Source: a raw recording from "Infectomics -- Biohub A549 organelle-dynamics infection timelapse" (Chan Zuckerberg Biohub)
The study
Live A549 human lung adenocarcinoma cells carrying a fluorescent organelle reporter are filmed on a combined label-free and light-sheet microscope, uninfected or infected with Zika or dengue virus, to follow organelles during infection.

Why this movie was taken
It is one of 12 dengue fields (MOI 5) in this experiment, here from well C4; uninfected fields with the same layout and contrast serve as comparison. Fields of one well may overlap, so they are not independent replicates. Top panel: fluorescence, green = G3BP1, a cytosolic protein that gathers in stress granules; magenta = mCherry viral infection sensor. From general knowledge, not the record, such sensors are anchored in the endoplasmic reticulum and move into the nucleus once cut by the viral protease. Bottom panel: label-free phase of the same field, one plane. 0.183 µm per pixel; 44 frames, 27.6 min apart, from 4 to 23.8 h after infection (taking the archive's hours post perturbation as the first frame). Fluorescence is a projection that may not span the whole cell depth, shown at gamma 0.7; bright parts can saturate. Bleaching, drift and focus are uncorrected. The recording was not chosen for its content and may be uneventful.

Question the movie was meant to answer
Do the distributions of the sensor and of G3BP1, and the cells' appearance in phase, change over this period, and if so when and in which cells?

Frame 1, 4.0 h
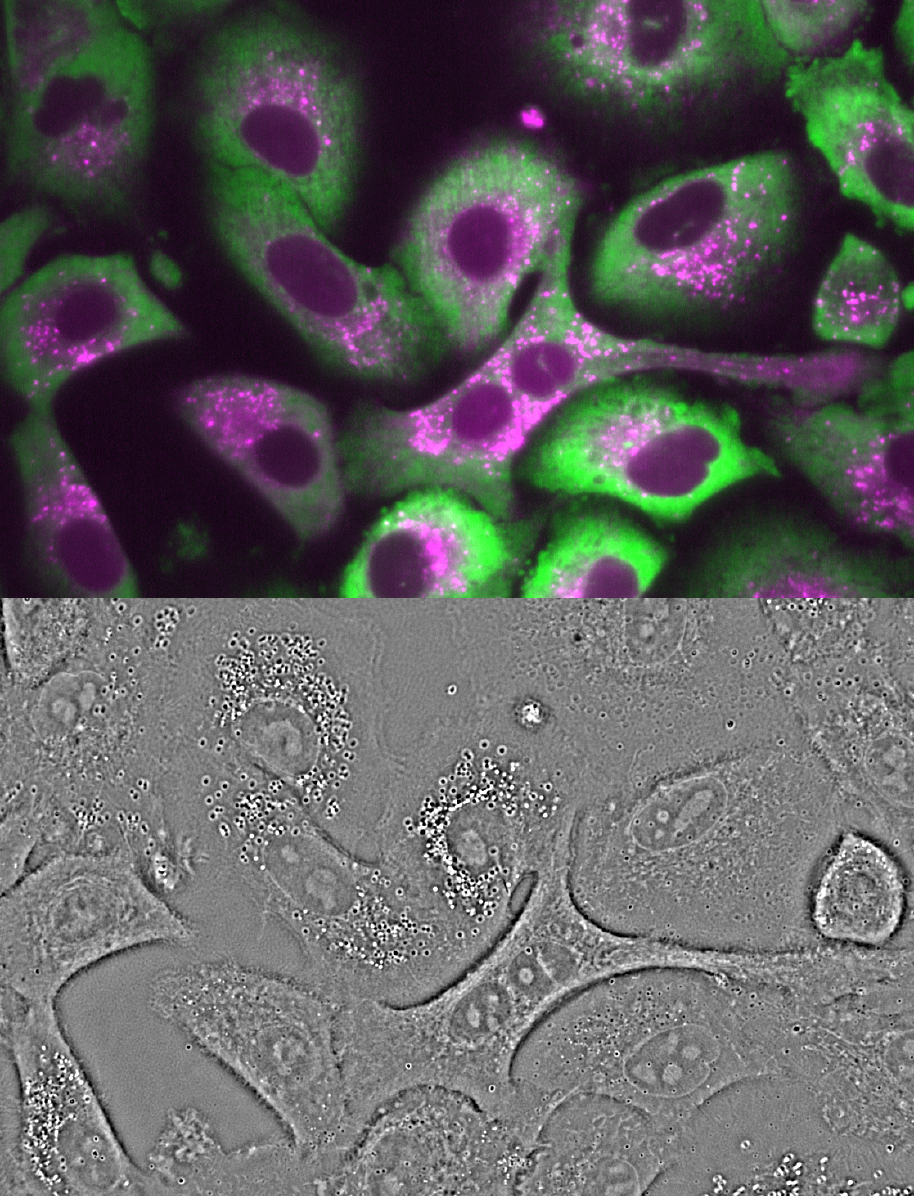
These A549 lung cells are being watched early in dengue infection, and at 4 h they look largely unstressed and show no clear sign of viral protease activity. Dengue's RNA genome is translated at the endoplasmic reticulum into one polyprotein, which the viral protease NS2B-NS3 helps cut. The sensor probably sits on that membrane until the protease frees its mCherry to enter the nucleus. G3BP1 binds RNA and, when translation initiation stalls, condenses with untranslated mRNA into stress granules; in other work, dengue often suppresses this response.

Here G3BP1 is spread through the cytoplasm and excluded from nuclei, with no convincing granules, although its level differs several-fold between cells. The sensor lies mostly in puncta beside the nucleus, perhaps lysosomes or other vesicles holding turned-over mCherry, rather than in an obvious reticulum. Nuclei already carry a weak, even sensor signal, so infection should be judged by a rise above this baseline within each cell.

In phase, most cells are flat and spread with distinct nucleoli. Several hold crowds of refractile droplets around the nucleus, probably lipid, while neighbours have few. One elongated cell appears to have two nuclei, and one small cell is compact with a strong phase edge, perhaps poorly attached.

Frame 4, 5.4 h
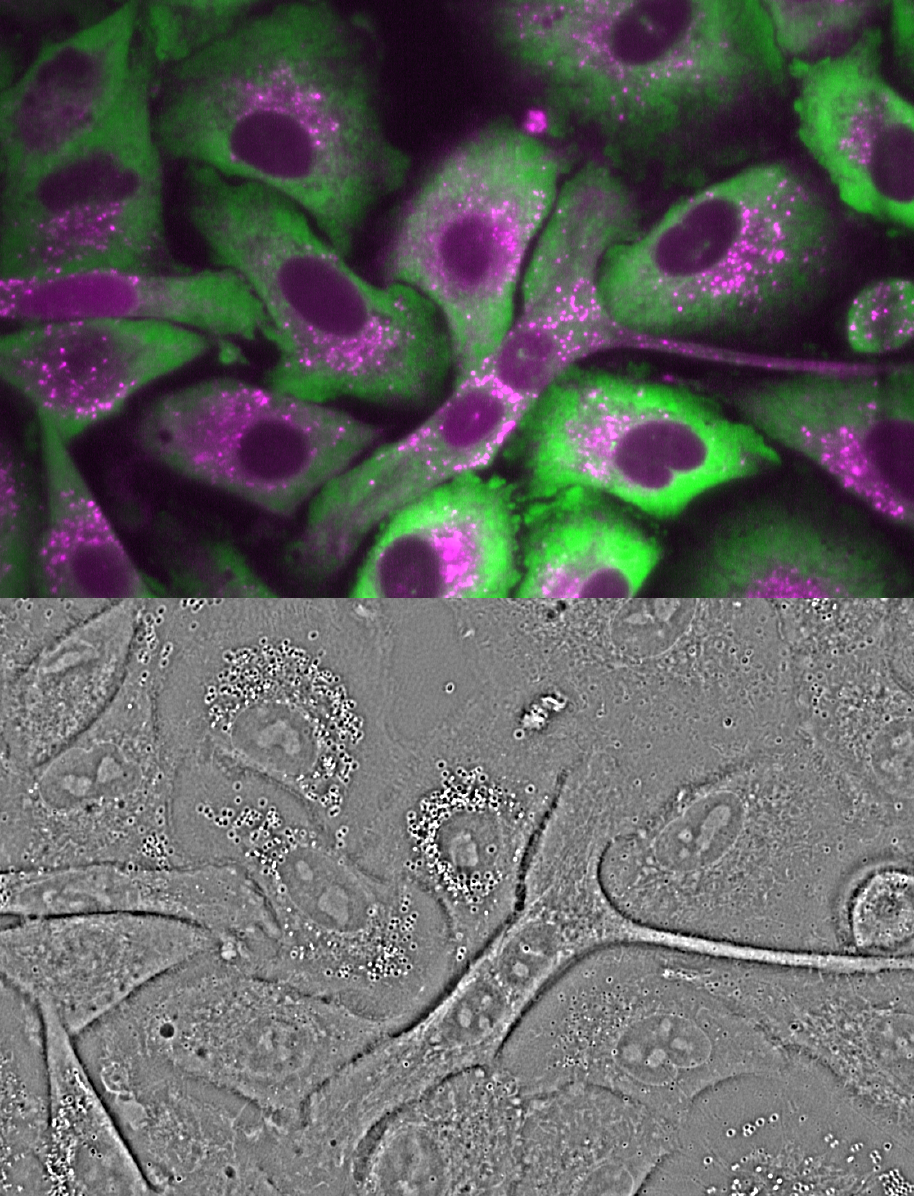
The cells are mainly crawling and re-spreading, with no sign yet of a field-wide response to dengue. The binucleate cell remodels its arms: the long process thins into a taut strand while broad extensions grow at the opposite end and between two neighbours, and its sensor puncta disperse from a dense perinuclear crowd. Neighbours spread into the bare gap, probably by ordinary actin-driven motility. The small compact cell rounds up by 4.9 h, which fits loosening adhesion, although rounding for division is possible.

An elongated cell that migrates in at the left has a nucleus clearly brighter for the sensor than the others. Protease cleavage could explain this, but its nucleus was already bright when it came into view, so high expression or the cell's thick, narrow shape is equally plausible. Other nuclei stay near their baseline.

G3BP1 remains diffuse, so stress granules are still not evident. One spreading cell gains a round vacuole that excludes G3BP1, perhaps a macropinosome.

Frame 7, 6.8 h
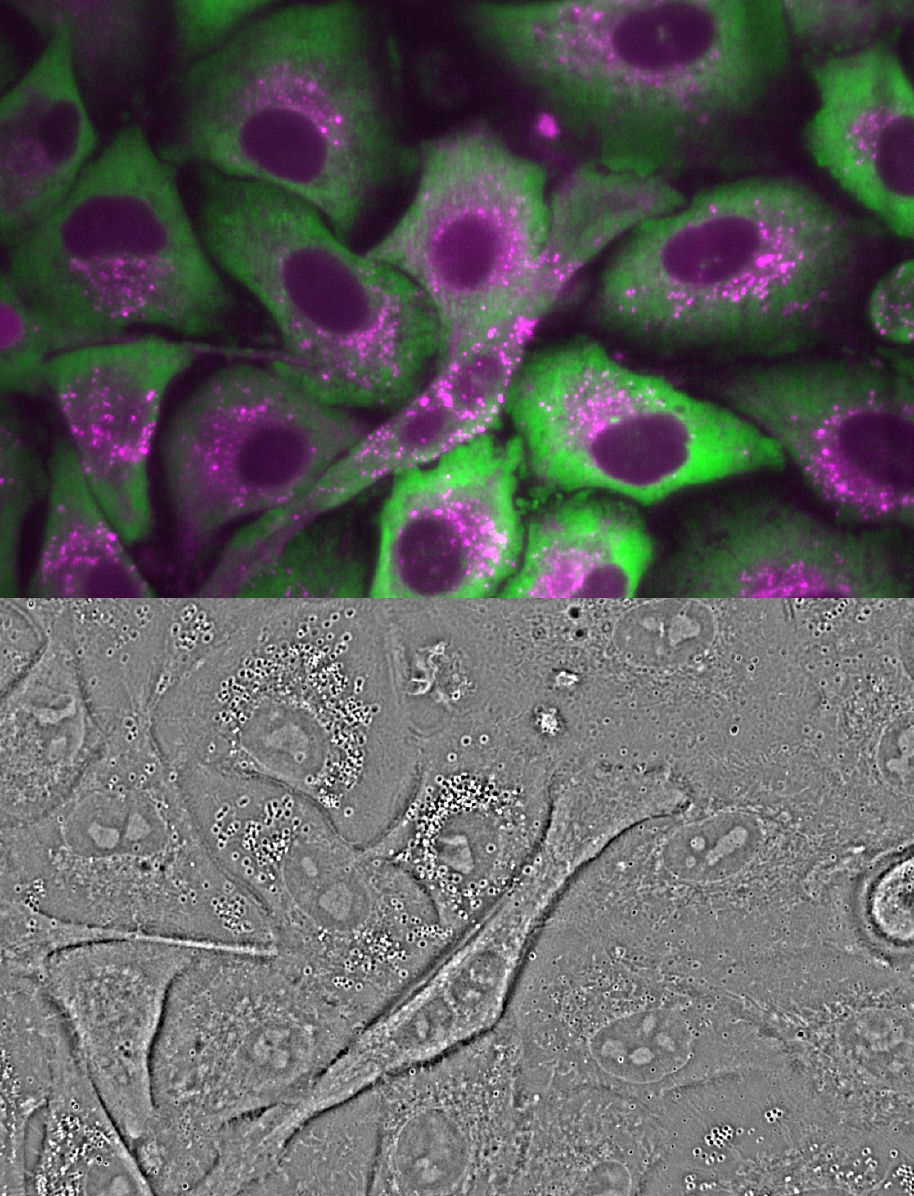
The cells are still mainly moving and changing shape, with no sign of a viral response. The binucleate cell loses its long strand by 5.8 h, probably because the far adhesion gave way and actomyosin pulled it in. It then stretches into a spindle, pushing one end between its neighbours, and its sensor puncta line up along the narrowed body. Its two nuclei do not brighten for the sensor.

The cell with the sensor-bright nucleus backs out of view, drawing its body into a thin process. Its nucleus stays bright, without a visible rise that would favour cleavage.

The G3BP1-rich cell's notched nucleus becomes a smooth oval by 6.3 h, as does a neighbour's, suggesting a passing dent or rotation. The vacuole noted earlier is gone by 5.8 h, which fits a short-lived macropinosome. The compact cell briefly turns teardrop-shaped, then rounds again without dividing, favouring poor attachment. G3BP1 stays diffuse.

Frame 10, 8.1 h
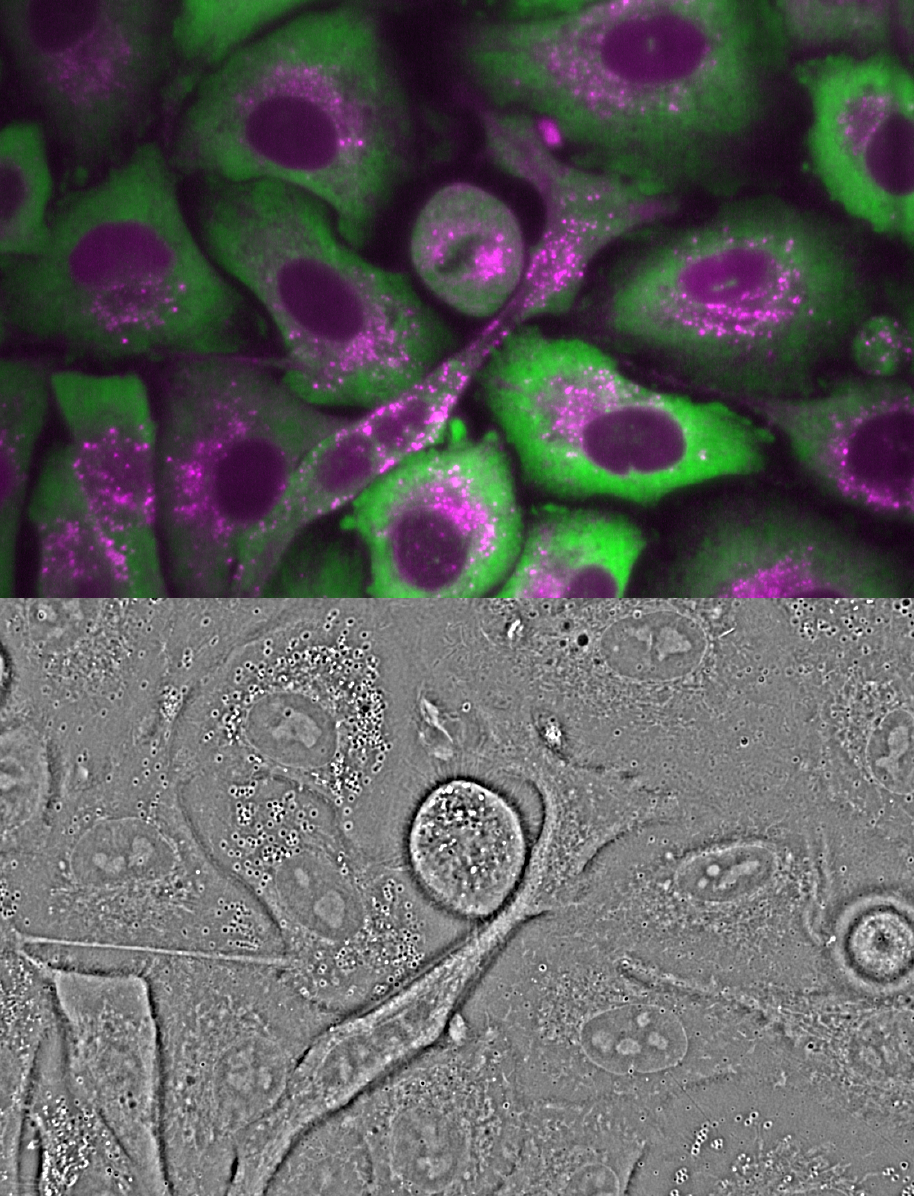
The droplet-rich cell beside the binucleate cell has entered mitosis, so at least this cell is still cycling about 8 h into the dengue exposure. At 7.7 h it was flat with an intact nucleus; by 8.1 h it is a smooth sphere whose central bar excludes both G3BP1 and the sensor, most likely chromosomes on a metaphase plate. The nuclear boundary is gone, so the envelope has probably broken down. Sensor puncta flank the bar, more on one side, as vesicles gathered near spindle poles would. Death by rounding is less likely, given the ordered bar and unblebbed surface.

The binucleate cell shifts its nuclei toward one end while the opposite end fans out and fills with puncta, probably carried along microtubules.

The first nuclear sensor rise is now under way. One oval nucleus increases step by step from 6.8 h and reaches nearly twice its early level by 8.1 h. It also narrows, so greater thickness may explain part of the gain, but early protease cleavage is plausible. The left-hand cell's nucleus rises slightly as well. G3BP1 stays diffuse elsewhere, and the compact cell remains round and undivided.

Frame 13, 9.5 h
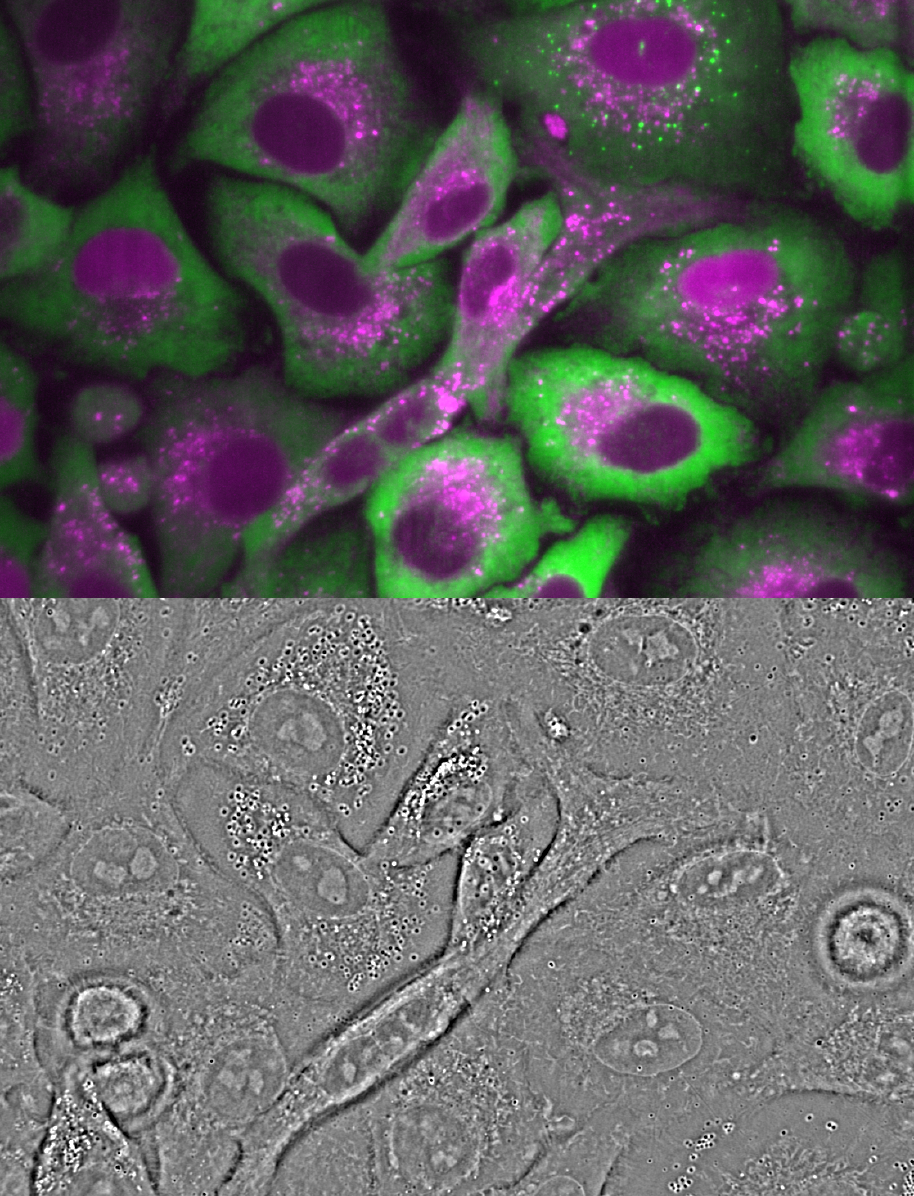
Infection is now becoming visible in individual cells. The large cell at the top, diffuse for G3BP1 at 8.6 h, has many fine scattered G3BP1 foci by 9.1 h; at 9.5 h they are somewhat fewer but brighter, the first convincing stress granules. Viral double-stranded RNA activating PKR, which would phosphorylate eIF2α and stall translation, is a plausible trigger. Its nucleus was already gaining sensor signal before the foci appeared and now has about twice its early level.

The oval nucleus that began rising by about 7 h doubles again between 8.1 and 9.5 h after its groove fades, now without further narrowing, so protease cleavage is more likely there. A left-hand neighbour's nucleus also rises. Neither cell has granules, and most other nuclei stay dark, as expected of asynchronous infection.

The mitotic cell split in two by 8.6 h, and its daughters re-form nuclei and spread, confirming division. Lipid droplets went mostly to one daughter. A cell at the right edge also rounds on retraction fibres at 8.6 h and re-spreads by 9.5 h, possibly another division. At lower left, two small round bodies appear at 9.5 h where an elongated cell had been retracting; whether they are daughters, detaching cells or dying fragments is unresolved.

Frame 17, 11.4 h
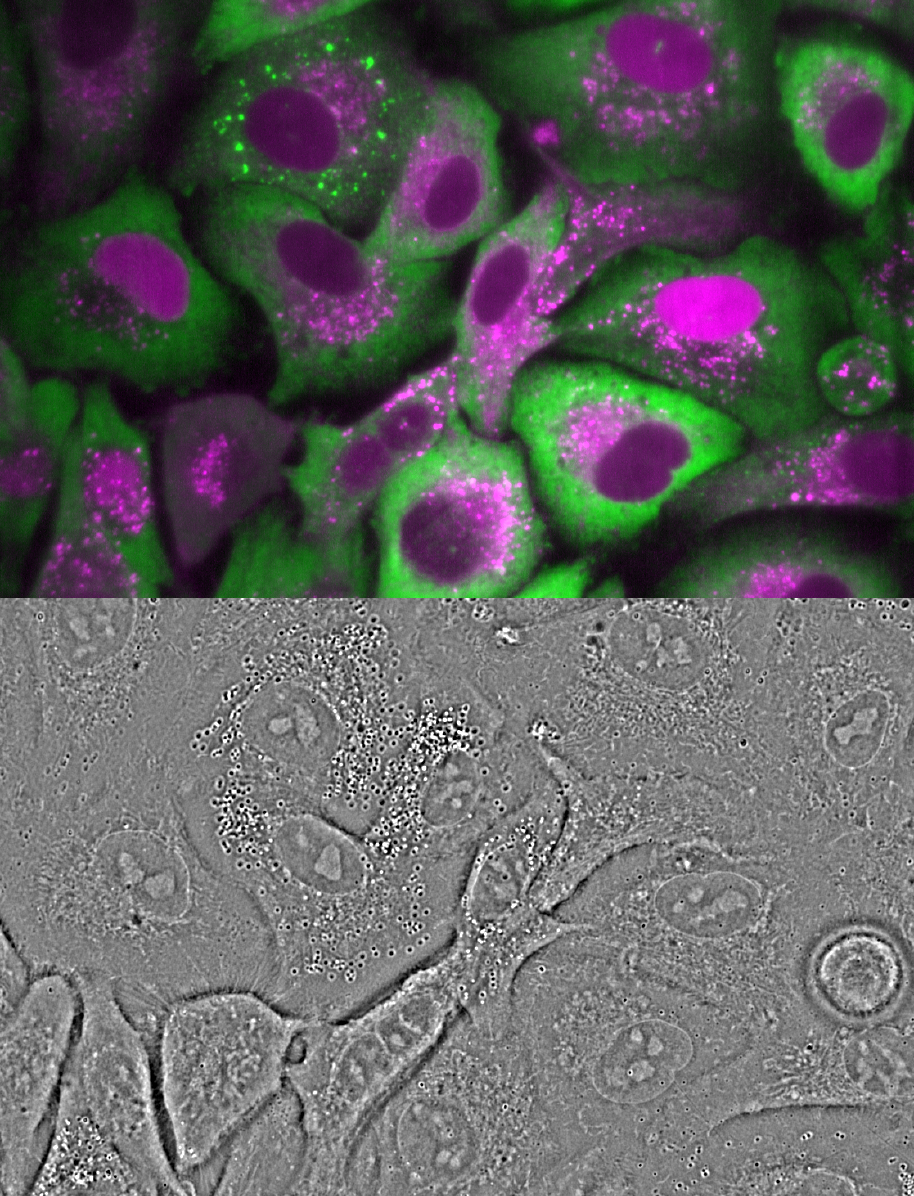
Stress granules prove transient and move from cell to cell, as expected if each infected cell activates and then shuts off the response on its own schedule. The large top cell keeps its G3BP1 foci at 10.0 h, has only a few near the nucleus at 10.4 h and is diffuse by 10.9 h, while its nucleus stays sensor-positive. Translation may have resumed, for instance through eIF2α dephosphorylation, or the virus may have suppressed assembly. The droplet-rich upper-left cell forms many small foci by 10.9 h, then fewer, larger ones by 11.4 h, suggesting fusion. Its nucleus remains dim, so granules need not follow a strong protease signal.

The oval nucleus brightens steadily while broadening, which strengthens the case for cleavage over thickness; that cell has shown no granules so far.

The two lower-left round bodies flatten into separate cells, so they were probably daughters. Beside them, a flat cell contracts into a polygon by 11.4 h, losing its distinct nucleus as sensor spreads through its cytoplasm: probably mitotic entry, although early death is possible. The G3BP1-rich cell's nucleus becomes lobed again, so its shape changes repeatedly.

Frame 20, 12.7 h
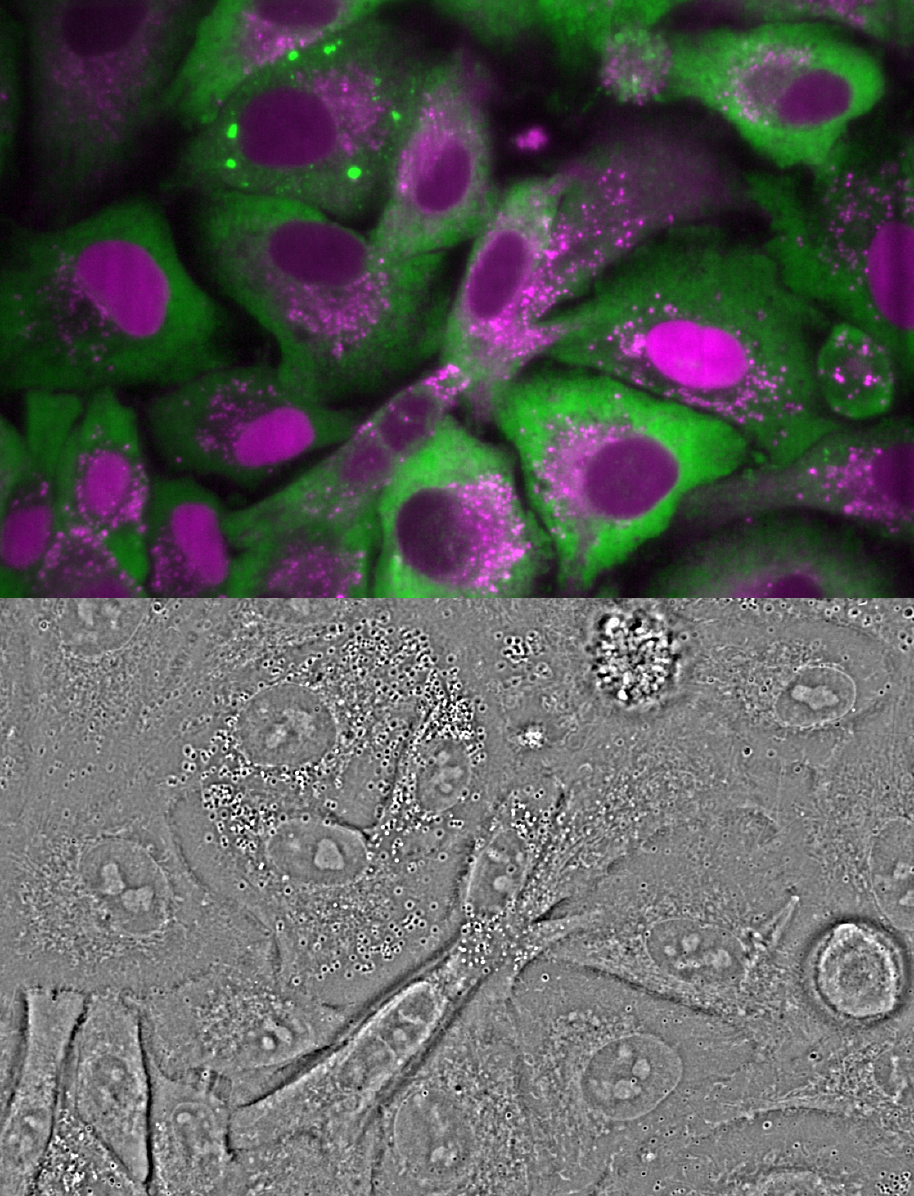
The large top cell, which had assembled and dissolved stress granules around 9 to 10 h, now dies. Still flat with a sensor-positive nucleus at 11.4 h, it is a shrunken ball of blebs by 11.8 h and never re-spreads, which fits apoptosis. G3BP1 remains in its blebs at first, then largely fades, perhaps leaking through a failing membrane, although the body may also lift out of the projection. Infection is a likely cause, but one cell cannot link its granules to its death. The G3BP1-rich neighbour moves into the vacated space.

The polygonal cell was mitotic: it splits by 11.8 h, and its blebbing daughters flatten with clear, sensor-positive nuclei by 12.7 h. Re-formed nuclei are probably importing soluble, possibly cleaved mCherry.

In the droplet-rich upper-left cell, many granules become a few large ones near the periphery, supporting coalescence, though some may have dissolved. The elongated lower-right cell shows tiny G3BP1 foci from 11.8 h, possibly the start of a response there.

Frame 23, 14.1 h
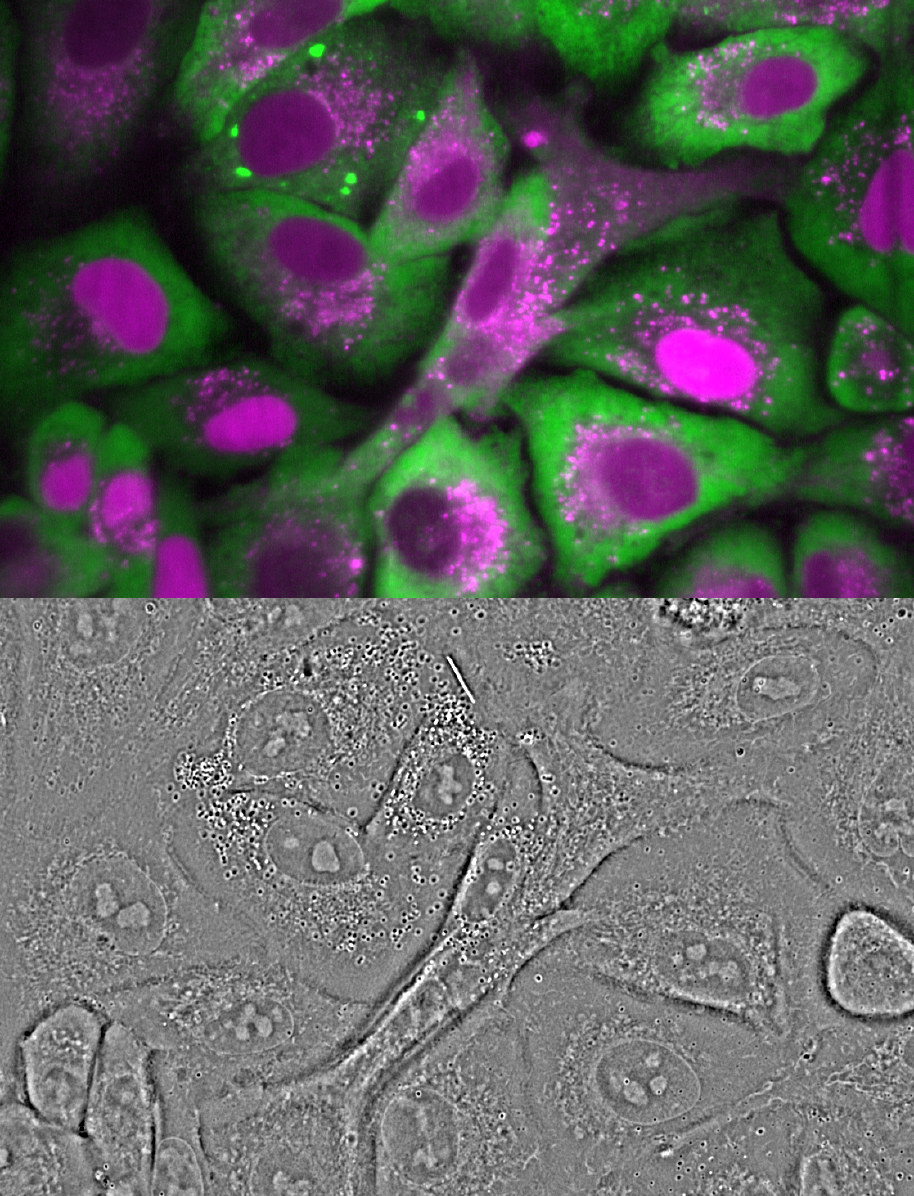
More cells now look protease-positive, yet division continues. The oval nucleus remains the brightest, and below it the cell with a previously dim nucleus now shows a modest rise in nuclear sensor without shrinking, so cleavage is probably beginning there. Neither cell has stress granules.

In the droplet-rich upper-left cell, by contrast, a few large G3BP1 granules persist at the periphery, now about 3 h after they appeared. Its stress response is therefore outlasting the brief one in the large top cell, perhaps through sustained translation arrest. The tiny foci in the elongated lower-right cell are no longer evident, so no sustained response developed.

A cell at the lower-right edge rounds up on retraction fibres at 13.2 h and is replaced by two spreading cells by 14.1 h, most likely daughters. The compact cell flattens on one side into a triangle, showing that it is alive and regaining adhesion. The binucleate cell moves both still-dim nuclei toward its puncta-filled fan, which extends farther between neighbours, probably by actomyosin and microtubule forces.

